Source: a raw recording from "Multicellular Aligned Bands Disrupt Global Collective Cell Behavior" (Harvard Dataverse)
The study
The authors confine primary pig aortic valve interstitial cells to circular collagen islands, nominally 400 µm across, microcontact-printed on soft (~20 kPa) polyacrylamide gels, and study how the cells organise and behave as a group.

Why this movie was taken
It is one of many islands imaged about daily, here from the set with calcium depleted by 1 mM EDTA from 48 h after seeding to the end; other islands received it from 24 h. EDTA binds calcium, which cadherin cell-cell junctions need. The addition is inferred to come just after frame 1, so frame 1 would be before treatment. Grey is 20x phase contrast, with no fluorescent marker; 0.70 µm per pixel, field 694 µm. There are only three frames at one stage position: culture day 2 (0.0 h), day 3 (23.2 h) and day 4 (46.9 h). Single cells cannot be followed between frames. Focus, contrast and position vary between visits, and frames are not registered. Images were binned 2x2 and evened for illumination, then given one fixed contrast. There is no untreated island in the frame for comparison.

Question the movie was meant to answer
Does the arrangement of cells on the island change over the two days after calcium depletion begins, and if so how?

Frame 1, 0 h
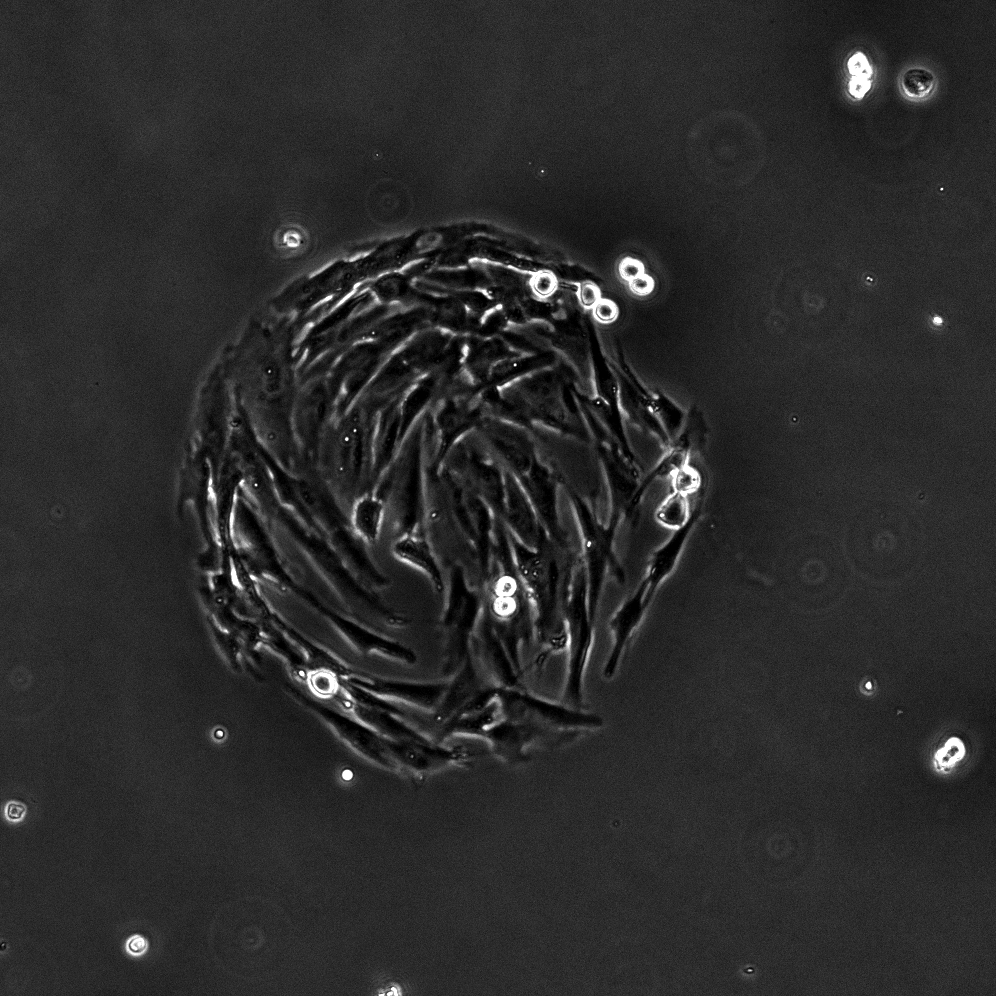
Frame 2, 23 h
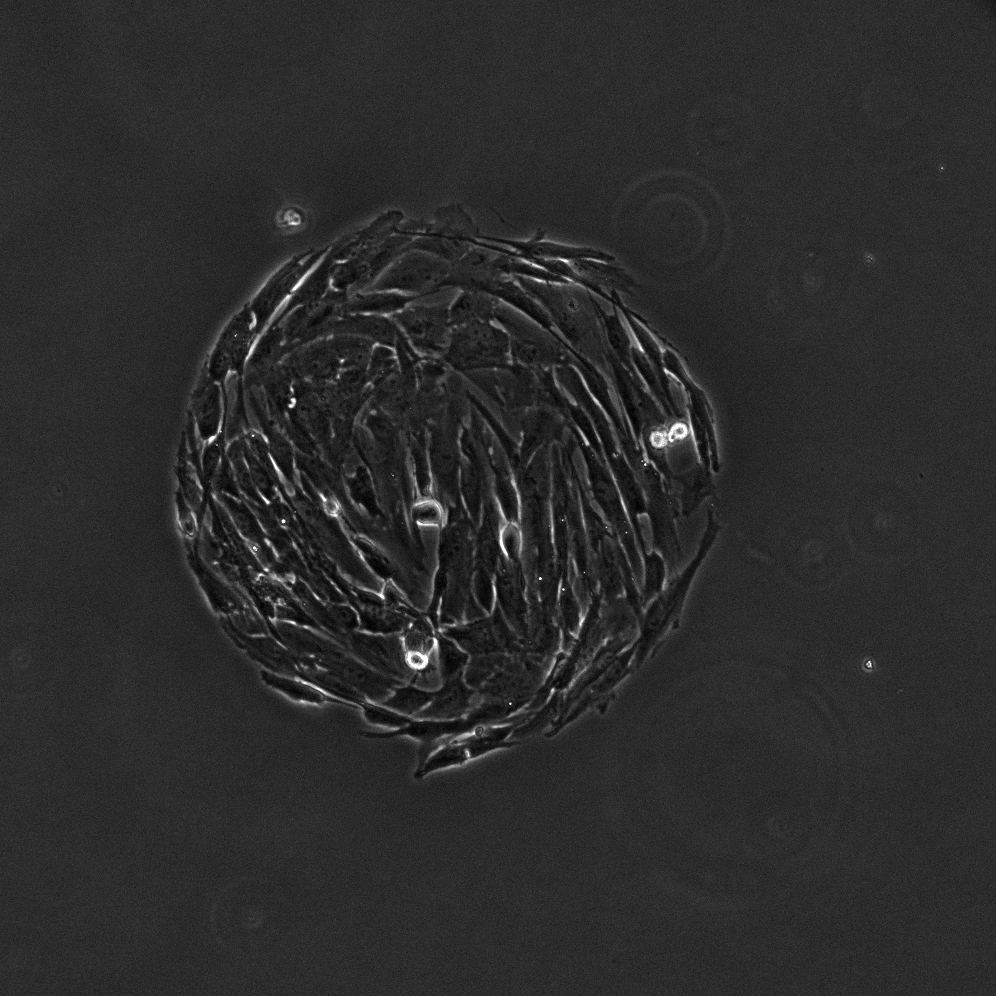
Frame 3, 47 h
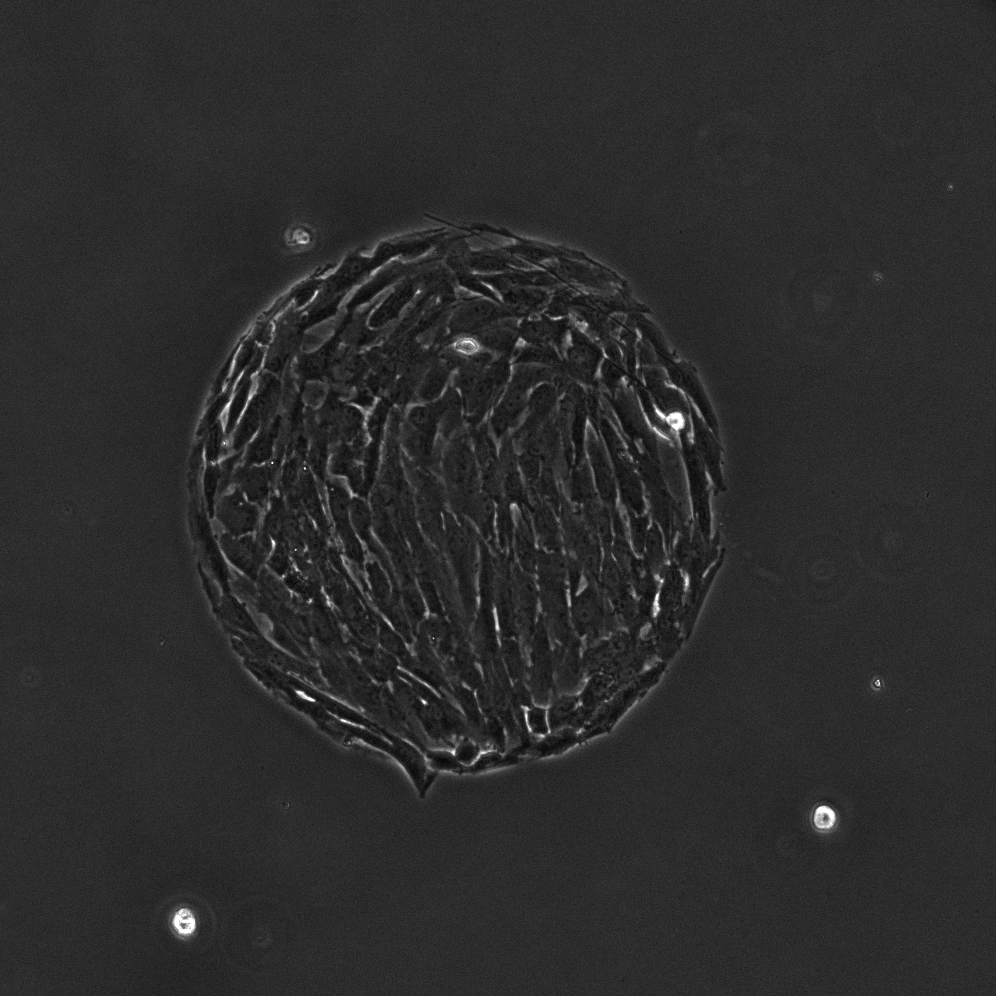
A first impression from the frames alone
The lower alignment defect moves out toward the rim close to a fixed spur, which may pin the pattern's axis. Seen: the pointed cell tip keeps its place relative to a fixed particle at all three visits. It grows from a small point into a clear spur beside an inward-curving edge. Over the same period the lower convergence of the files moves out to the rim and ends within a few tens of micrometres of the spur, and the axis between the folding points does not visibly turn. Established: two half-turn defects on a perfect disc have no preferred axis, so their orientation should be arbitrary or drift. Inference: a small boundary flaw or anchor could choose where the pole settles. Alternatively, the pole's tension could enlarge the spur, although a small point was already there at 0 h. One island cannot exclude chance coincidence.

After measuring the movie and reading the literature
Does a rim flaw anchor the cell pattern?
On one disc of valve cells a small flaw on the rim stayed put for two days while the point where cell rows converge moved out toward the rim, but across six discs such points were no closer to rim flaws than chance, and every disc kept its main direction anyway.

The decisive tests of pinning, printed notches, labelled collagen and hourly imaging, cannot be run on these files. The test that can be run, whether poles sit near rim flaws across islands, came out null.

Elongated cells that line up with the edge of a disc normally leave two poles where rows converge. The first reader proposed that one pole moved to the rim beside a fixed spur, and that the spur fixed the pattern's axis.

Seen: the spur is real and fixed. Relative to a particle on the gel, its tip shifts about 12 µm in 47 h and its bearing stays at -95 to -96°. It is already about 20 µm outside the fitted circle at 0 h, so it sharpens rather than lengthens. The cell body lies on opposite sides of the tip at 23 and 47 h, which suggests a spot on the substrate, though cells cannot be followed.

Seen: the lower pole moves out, r/R about 0.6, 0.7, 0.93. The axis holds: the central director turns at most 9°, although the upper pole wanders and returns.

Against pinning: the pole drifts away from the spur in bearing, from about 4° to 16°, and ends about 64 µm away. Over six islands, poles lie a mean 87.5° from the largest small rim flaw, against 89.9° by chance (n=11, p=0.39); only 2 of 11 are within 20°. Adding A1_ROI11's vertex by hand gives 3 of 12. In A2_ROI15 a pole moves from 0.71 to 0.94 on smooth rim while its largest notch attracts none. Outward movement is common: 6 of 8 trackable poles in the five other islands, with one flat and one inward. A steady axis is universal here: 6 of 6 islands stay within 6-12°. Neither therefore needs a spur.

For pinning: the spur is this island's largest real rim irregularity at 47 h, and in A1_ROI11 a left vertex keeps its bearing within 5° for 71 h with files fanning from it. That is one island, and its left pole is measurable only at 0 h. Six islands cannot exclude pinning in a minority; A2_ROI13's cut outline suggests gross shape matters.

Artefact is unlikely: no projection or time-averaging, and registration used fixed marks. Smoothing affects the pole's exact place, and daily sampling could hide turning between visits.

The nearest paper opened, PMC8767198, already gives two half-turn defects in a disc near r/R 0.67, moved by boundary shape. The source paper could not be read. No untreated island was offered, so the role of EDTA, and the cause of outward movement and axis retention, are untested. Verdict: observation mostly real; pinning unsupported and most likely coincidence.

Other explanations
1. The flaw pins the pole (about 10% for this island). For: fixed spur; same sector; after excluding the particle that touches the mask it is this island's largest rim irregularity at 47 h, offset 19° in that measurement; and A1_ROI11, whose left vertex keeps bearing -179, -178, -177, 178° over 71 h, within about 16 px per axis (11 µm; 19 px, 13 µm in y) of a fixed crystal, with files fanning from it. Against: growing offset; null across islands. A random single flaw is within 16° of one of two poles 18% of the time, the nearest of four 54%. In A1_ROI11 the left +1/2 is detected only at 0 h and the smallest scale; the later fan there is by eye. 
2. Pole tension enlarges the spur (about 7%). For: concave edges beside it at 47 h. Against: nub at the same radius at 0 h with the pole about 90 µm away; the spur's cells run along the rim. No traction data. 
3. Artefact (about 5%). Stage offsets are removed by particle registration; single-plane frames, no projection or time-averaging. Binning, illumination evening and fixed contrast could not create a spur or a 0.3 R shift, but spatial smoothing sets the pole's exact place, and sparse cells and bright halos at 0 h weaken the first fix. Daily excerpting could hide turning between visits, so 'steady' means steady at visits. 
4. EDTA effect: untestable; no untreated movie offered.

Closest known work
NEAREST: PMC8767198 (opened by passages). Calculates spindle-cell alignment and defect positions in discs and non-circular shapes from elastic energy; restates Duclos et al. 2017 (not opened), two +1/2 defects with equilibrium r/R 5^-1/4 = 0.669. Same: two poles in an edge-aligned disc, and boundary shape setting defect position. Differs: static, smooth boundary; corner singularities left to future work. What is left as new here: poles recorded beyond 0.67 (to about 0.93) in daily images of valve cells, and the null flaw-to-pole test; both small. 
PMC5789434 (opened by passages): liquid-crystal theory; defects assemble near the boundary, and pattern rotation disappears for sufficiently symmetric confinement. Same principle; not cells. 
PMC8478414 (opened by passages): fibroblasts in 344 µm circles align radially at the rim. Same format; different pattern, no pinning. 
PMC9637202 (abstract only): wall layers in confined active nematics; different system.

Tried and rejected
My own first reading that the axis 'is not still' was based on the line between poles, with a diffuse upper pole; the central director overturned it. Structure-tensor defects were checked at ten scales because single-scale results split the lower pole. First mask failed on sparse EDTA24h frames; wider closing used after. Template match of the faint rod failed (correlations 0.28-0.31); registered crops inspected instead. The rim test uses a fitted circle with a local median baseline, so it removes broad cuts and tests small flaws only. Contrary or awkward readings: A2_ROI13's upper pole moves inward (0.88 to 0.77) and is missed in frame 2; A2_ROI15's upper pole goes 0.67, 0.78, 0.70; A1_ROI17's 30° pole is lost in frame 4. A1_ROI13 and A1_ROI12 not opened (limit of five).

